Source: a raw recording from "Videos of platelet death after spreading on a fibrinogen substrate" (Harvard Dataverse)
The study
The depositors filmed blood platelets on a 100 ug/ml fibrinogen substrate by epifluorescence; the collection concerns platelet death after spreading. It holds three distinct videos, with no designated control. Species, label and any agonist are not recorded, and not every platelet shown necessarily dies.

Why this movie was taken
It is one recording of the collection, not chosen for a particular event, and may be uneventful. The source video (302 frames) moves between fields and was split at the stage jumps; this is field 4 of 5, source frames 276-291 (16 frames). The earlier history of these cells is not shown, and fields from one file are not independent experiments. It is a single grey fluorescence channel; a membrane or surface label is only inferred from bright outlines, and brightness is not a known readout of calcium or viability. Whether flow was applied is not recorded. Scale is about 0.096 um per pixel, field 46 x 34 um. Frame interval, real times and time since adhesion are unknown. Focus and stage position vary, so whole-field blur, shifts or brightness changes are likely instrumental; the brightest areas may be saturated. Frames come from the green component of a lossy pseudocoloured AVI, with 4x4 pixel averaging, one fixed linear contrast, and no registration or bleach correction.

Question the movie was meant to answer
What, if anything, changes in the shape, outline and fluorescence of platelets on fibrinogen during this brief view?

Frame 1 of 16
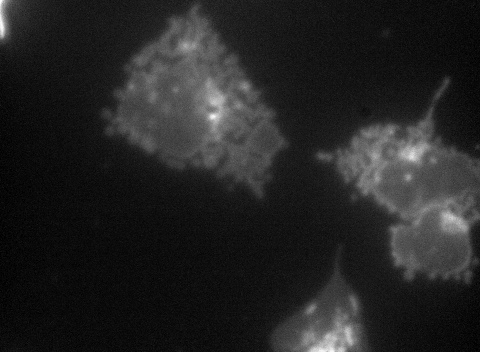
These are adherent platelets, anucleate cell fragments that grip immobilised fibrinogen through integrin αIIbβ3. In other work, that engagement signals through Src and Syk kinases to drive actin assembly: filopodia reach out, lamellipodia fill between them, and granules and organelles gather toward the centre. Some spread platelets later die, with sustained calcium entry, mitochondrial failure, phosphatidylserine exposure, and membrane ballooning or vesicle shedding. The movie asks whether outlines or fluorescence change in that direction over a brief view.

These platelets have already spread, but not alike. The largest adherent body, about 18 by 20 µm, is big for a single platelet and may be more than one in contact. Its margin is knobbly rather than a smooth lamellipodium, and a coarse, mottled network surrounds a smoother, more uniform area. Two platelets touching nearby also have smooth domains bordered by beaded edges, and the upper one keeps a slender process, as does the tapered cell below. If the dye marks membrane, the brightest patches are probably folded membrane or clustered organelles, where more membrane lies in the light path.

The beaded rims and smooth domains could be blebbing and ballooning, but retraction after spreading or uneven adhesion would look similar. One frame cannot establish death.

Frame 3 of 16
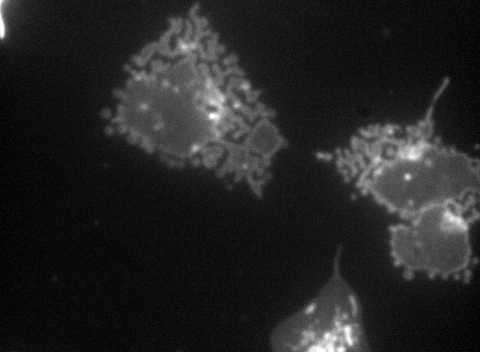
The platelets hold their footprint over this interval. The slender processes, the knobs on each margin and the contact between the two neighbours all keep their places, so no cell is visibly spreading, retracting or ballooning. Edges sharpen in every cell at once, so the gaps now visible in the large body's periphery come from better focus, not sudden fragmentation.

What I called a mottled network is a fringe of beaded, branching membrane strands separated by dark gaps, around thinly rimmed smooth domains. Such a fringe probably forms when a spread sheet retracts or breaks up and leaves membrane anchored to fibrinogen by integrin. Blebbing or vesiculation remains possible, but its formation preceded this view. The tapered cell has a smooth margin without beads, so the platelets are in different states.

Inside the large smooth domain, small bright puncta change arrangement between frames while the fringe stays put. They may be vesicles or organelles drifting in fluid cytoplasm, though the focus shift could also bring different ones into view.

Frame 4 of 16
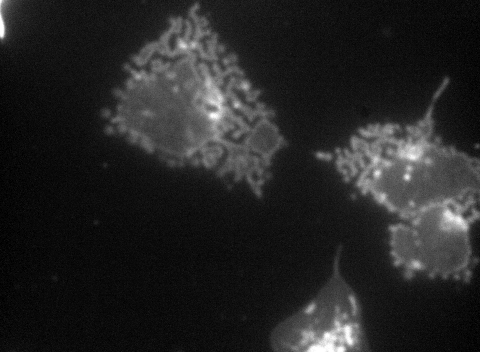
The platelets keep their grip and their outlines, while the small bodies inside the smooth domains keep moving. In the upper of the two touching platelets, one bright punctum stays nearly in place as a second appears beside it, and others appear near the fringe and along the rim. Its lower neighbour also gains a bright spot near its outer edge, and puncta in the large body have rearranged again.

The fringe strands remain recognisable, so a simple focus change is now a weaker explanation, though bodies could still drift in from above or below the focal plane. They are probably vesicles or organelles loose in fluid cytoplasm, or beneath raised membrane. In the tapered cell, by contrast, most bright bodies hold position, as if crowded or tethered by cytoskeleton. That difference would fit a loosened interior in the fringed platelets, but it does not show that they are dying.

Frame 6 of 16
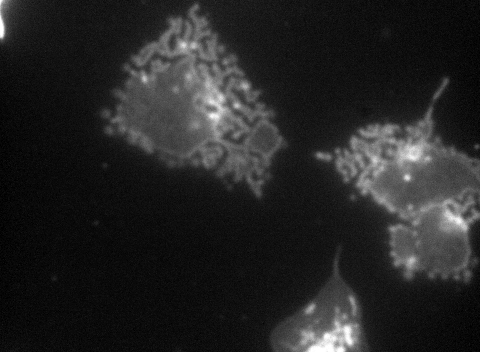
The fringed platelets keep a fixed framework while small bodies move within or over it, and the bodies now seem to be of two kinds. In the upper touching platelet, the central punctum holds its place, while its companion and the bright bodies along the nearby rim have gone, leaving a thin, continuous membrane edge. In the large body, one punctum in the smooth domain likewise stays put as an elongated one disappears, another appears near the brightest membrane folds, and a bright one turns up at the opposite margin.

The persistent bodies are probably attached to membrane or remaining cytoskeleton, and the others loose vesicles or organelles jostled by thermal motion. Their losses could suggest granule secretion, but gains elsewhere make drifting in and out of focus likelier. No consistent direction of transport emerges.

The strands, slender processes and tapered cell's clustered bodies hold position, so there is still no sign of active retraction, ballooning or shedding.

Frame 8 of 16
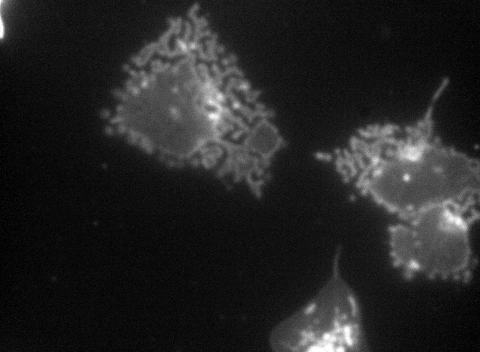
The large platelet body keeps its fringe anchored while a soft-edged body seems to travel through or over its smooth domain. If it is the same object throughout, it leaves the neighbourhood of the brightest membrane folds and covers roughly 2.5 µm toward the middle in two successive steps. A punctum only a few micrometres away stays put, so stage drift cannot explain the motion. In the upper touching platelet, a second body likewise appears to move out from beside the bright patch, fading and elongating, while the central punctum barely shifts.

These are probably loose vesicles or organelles diffusing past tethered ones. Two steps in the same direction are too few to show motor-driven transport, and other spots along the large body's rim come and go without a shared direction.

The fringe strands, slender processes and tapered cell's clustered bodies remain in place. Internal mobility therefore continues without visible retraction, ballooning or shedding, and it does not reveal whether these platelets are alive.

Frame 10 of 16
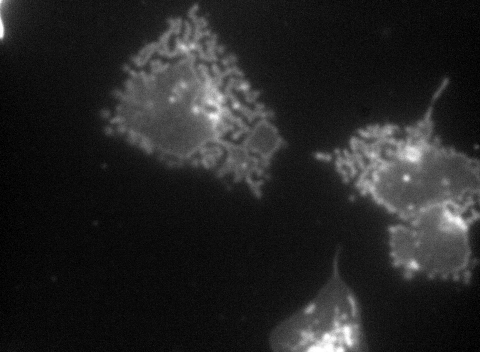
The large platelet's loose bodies keep wandering while its anchored fringe holds. The soft-edged body that had moved toward the middle does not continue; if it is the same object, it turns about 1 µm toward the persistent punctum, then lingers roughly 0.9 µm from it. That weakens motor-driven transport and favours confined diffusion or temporary tethering. The persistent punctum itself stays at its site, now the dimmer of the two, so it still looks anchored. A third body appears beside the brightest folds and stays there, and a fourth slides about 0.9 µm inward from near the fringe toward the lingering one.

The margin farthest from those folds also changes: its bright beads come and go, then haze spreads over the adjoining smooth domain. Because the other platelets stay sharp, this is probably local, perhaps raised membrane or bodies drifting above focus. It could be early ballooning, but the outline has not expanded.

In the upper touching platelet, the mobile body drifts farther from the bright patch past a steady central punctum. The tapered cell's cluster remains in place.

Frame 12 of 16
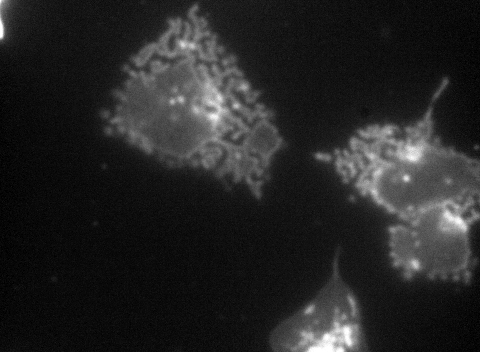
The large platelet's interior remains mobile while its adhesive fringe stays put. Two bright bodies in its smooth domain, about 1.8 µm apart before, now lie side by side at roughly 0.8 µm, with a fainter one nearby and another dim one appearing below. They may have met by chance while diffusing in a confined space, or be tethered to the same membrane or cytoskeletal remnant; their identities are uncertain across so few frames, and closeness does not show fusion. The body beside the brightest folds holds its place, as if attached.

The haze I raised as possible early ballooning has largely cleared without any outward movement of the margin, so passing out-of-focus bodies are now likelier. Brief spots along that margin and in the upper touching platelet's fringe also came and went.

In that upper platelet the central punctum stays fixed and the drifting body barely moves. Slender processes, cell contacts and the tapered cell's cluster persist, so there is still no visible retraction or shedding.

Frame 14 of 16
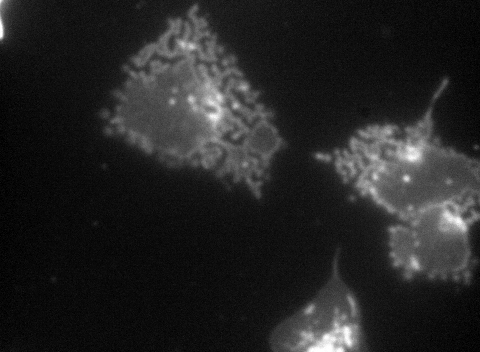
The large platelet's loose bodies separate again while the fringe still grips the fibrinogen. The close pair I described has come apart: one bright punctum and the fainter, persistent one above it stay put, while the other partner dims as it moves off, and a bright body then lies about 1.8 µm from the punctum, near the brightest folds. The body already beside those folds is still at its own site, now next to this arrival, so the partner most likely wandered there, a move of roughly 0.9 µm. The body by the folds therefore still looks attached. The separation argues against fusion or a stable link, and suits a chance meeting by diffusion.

In the upper touching platelet, the rim segment between fringe and smooth domain loses its continuous bright edge: an elongated bead flares on it, then separate spots remain. The same segment has beaded and smoothed over before, so vesicles or membrane folds pausing at the rim are likelier than damage. Its central punctum and drifting body hold still.

Outlines, slender processes and the tapered cell's cluster persist, so internal mobility continues without visible retraction, ballooning or shedding.

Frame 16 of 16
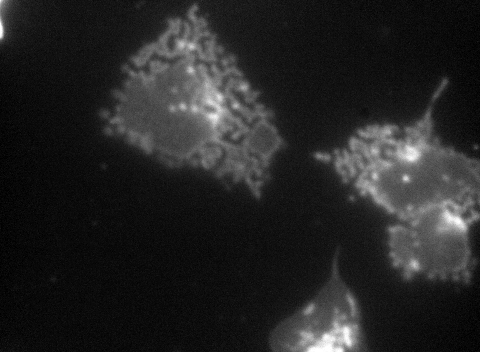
The large platelet's interior is still mixing inside an anchored framework. The bright punctum that had settled in the smooth domain shifts about 0.7 µm, passing through a smeared shape that suggests motion during exposure, while the faint persistent one above it stays, as it has since the first frame. The wanderer that had reached the folds is no longer there, and a bright body now lies about 1 µm back toward that punctum, so it has probably turned round. The body beside the folds keeps its place, and the three form a short, evenly spaced row; a further bright one appears near the upper fringe. Since two of the three have just moved, the row is probably chance, though bodies strung along a membrane fold or cytoskeletal remnant remain possible.

In the upper touching platelet, the drifting body dims and moves back slightly toward the steady central punctum, again favouring confined wandering over directed transport.

Outlines, slender processes, cell contacts and the tapered cell's cluster persist to the end. This view therefore shows stable adhesion with local internal mobility, probably after an earlier breakup of the spread edge, and catches no platelet visibly retracting, ballooning or shedding. It cannot settle whether they are alive.

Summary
Platelets grip immobilised fibrinogen mainly through integrin αIIbβ3, and in other work that engagement drives actin-based spreading. Here spreading was already over at frame 1; frame interval and time since adhesion are unknown. The large body and the two touching platelets carried smooth domains bordered by fringes of beaded, branching strands. The fringes probably remained when an earlier spread sheet broke up, leaving membrane anchored. In another recording of this collection, probably under flow, a spread platelet's sheet opened into a similar network between two successive frames while keeping its footprint, so break-up in place is likelier than retraction. The tapered cell, partly outside the field, had a smooth margin and a dense cluster of bright bodies.

From frames 1 to 16 this framework held: strands, slender processes and cell contacts kept their places. The gaps became clear by frame 3 because focus improved. Small bodies in the smooth domains kept rearranging. In the large platelet one apparently moved about 2.5 µm toward the middle by frame 8, then settled beside a punctum that stayed fixed throughout. Another met it at frame 12, left toward the brightest folds by frame 14, and at frame 16 probably came back, making a short row with a body fixed beside the folds. The turns and pauses suit confined diffusion with temporary tethering, although identities are uncertain.

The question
The movie answers this partly. Platelet shape and outline do not visibly change: frames 4, 8, 12 and 16 show the same strands, processes and contacts, and covered area stays within about 2%, with no clear spreading, retraction, ballooning or shedding. Fluorescence changes locally, as puncta move, appear and fade in the large body and upper touching platelet (frames 4, 8, 12, 16), and the lower one gains a bright spot at frame 4 that lasts to the end. Haze along one margin around frames 10–11 largely cleared by frame 12, and part of the upper platelet's rim alternated between beaded and smooth (frames 4, 6, 9, 10, 13). The sharpening from frame 1 to frame 4 is mainly focus. Without an identified dye, a viability marker or earlier history, brightness cannot be read as calcium or death, and no platelet is seen dying.

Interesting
1. The fringe encloses a small, rimmed, smooth island in the large body (frames 4–16). It could be a patch of sheet that resealed as surrounding membrane opened into strands, or a piece of another platelet. The structure is clear, its origin a guess. On collagen, spread phosphatidylserine-exposing membrane breaks up into microvesicles [PMC5459805]; whether these strands are related is unknown. Filming from adhesion with membrane, actin and annexin V labels, then electron microscopy, would test this.

2. Loose bodies wander while neighbours stay nearly fixed. This could mean a loosened cytoskeleton, or vesicles outside the membrane. I am fairly sure of mobility, but unsure of identity or location. Faster three-dimensional tracking with granule, mitochondrial and actin markers would help, as would an impermeant quencher to test exposure to the medium.

3. A beaded line divides the lower touching platelet into two unequal lobes (frames 4–16). It may be a membrane fold, an internal boundary or contact between two fragments. Persistence is clear, but meaning is uncertain. Photobleaching a cytosolic dye in one lobe would show whether they connect.

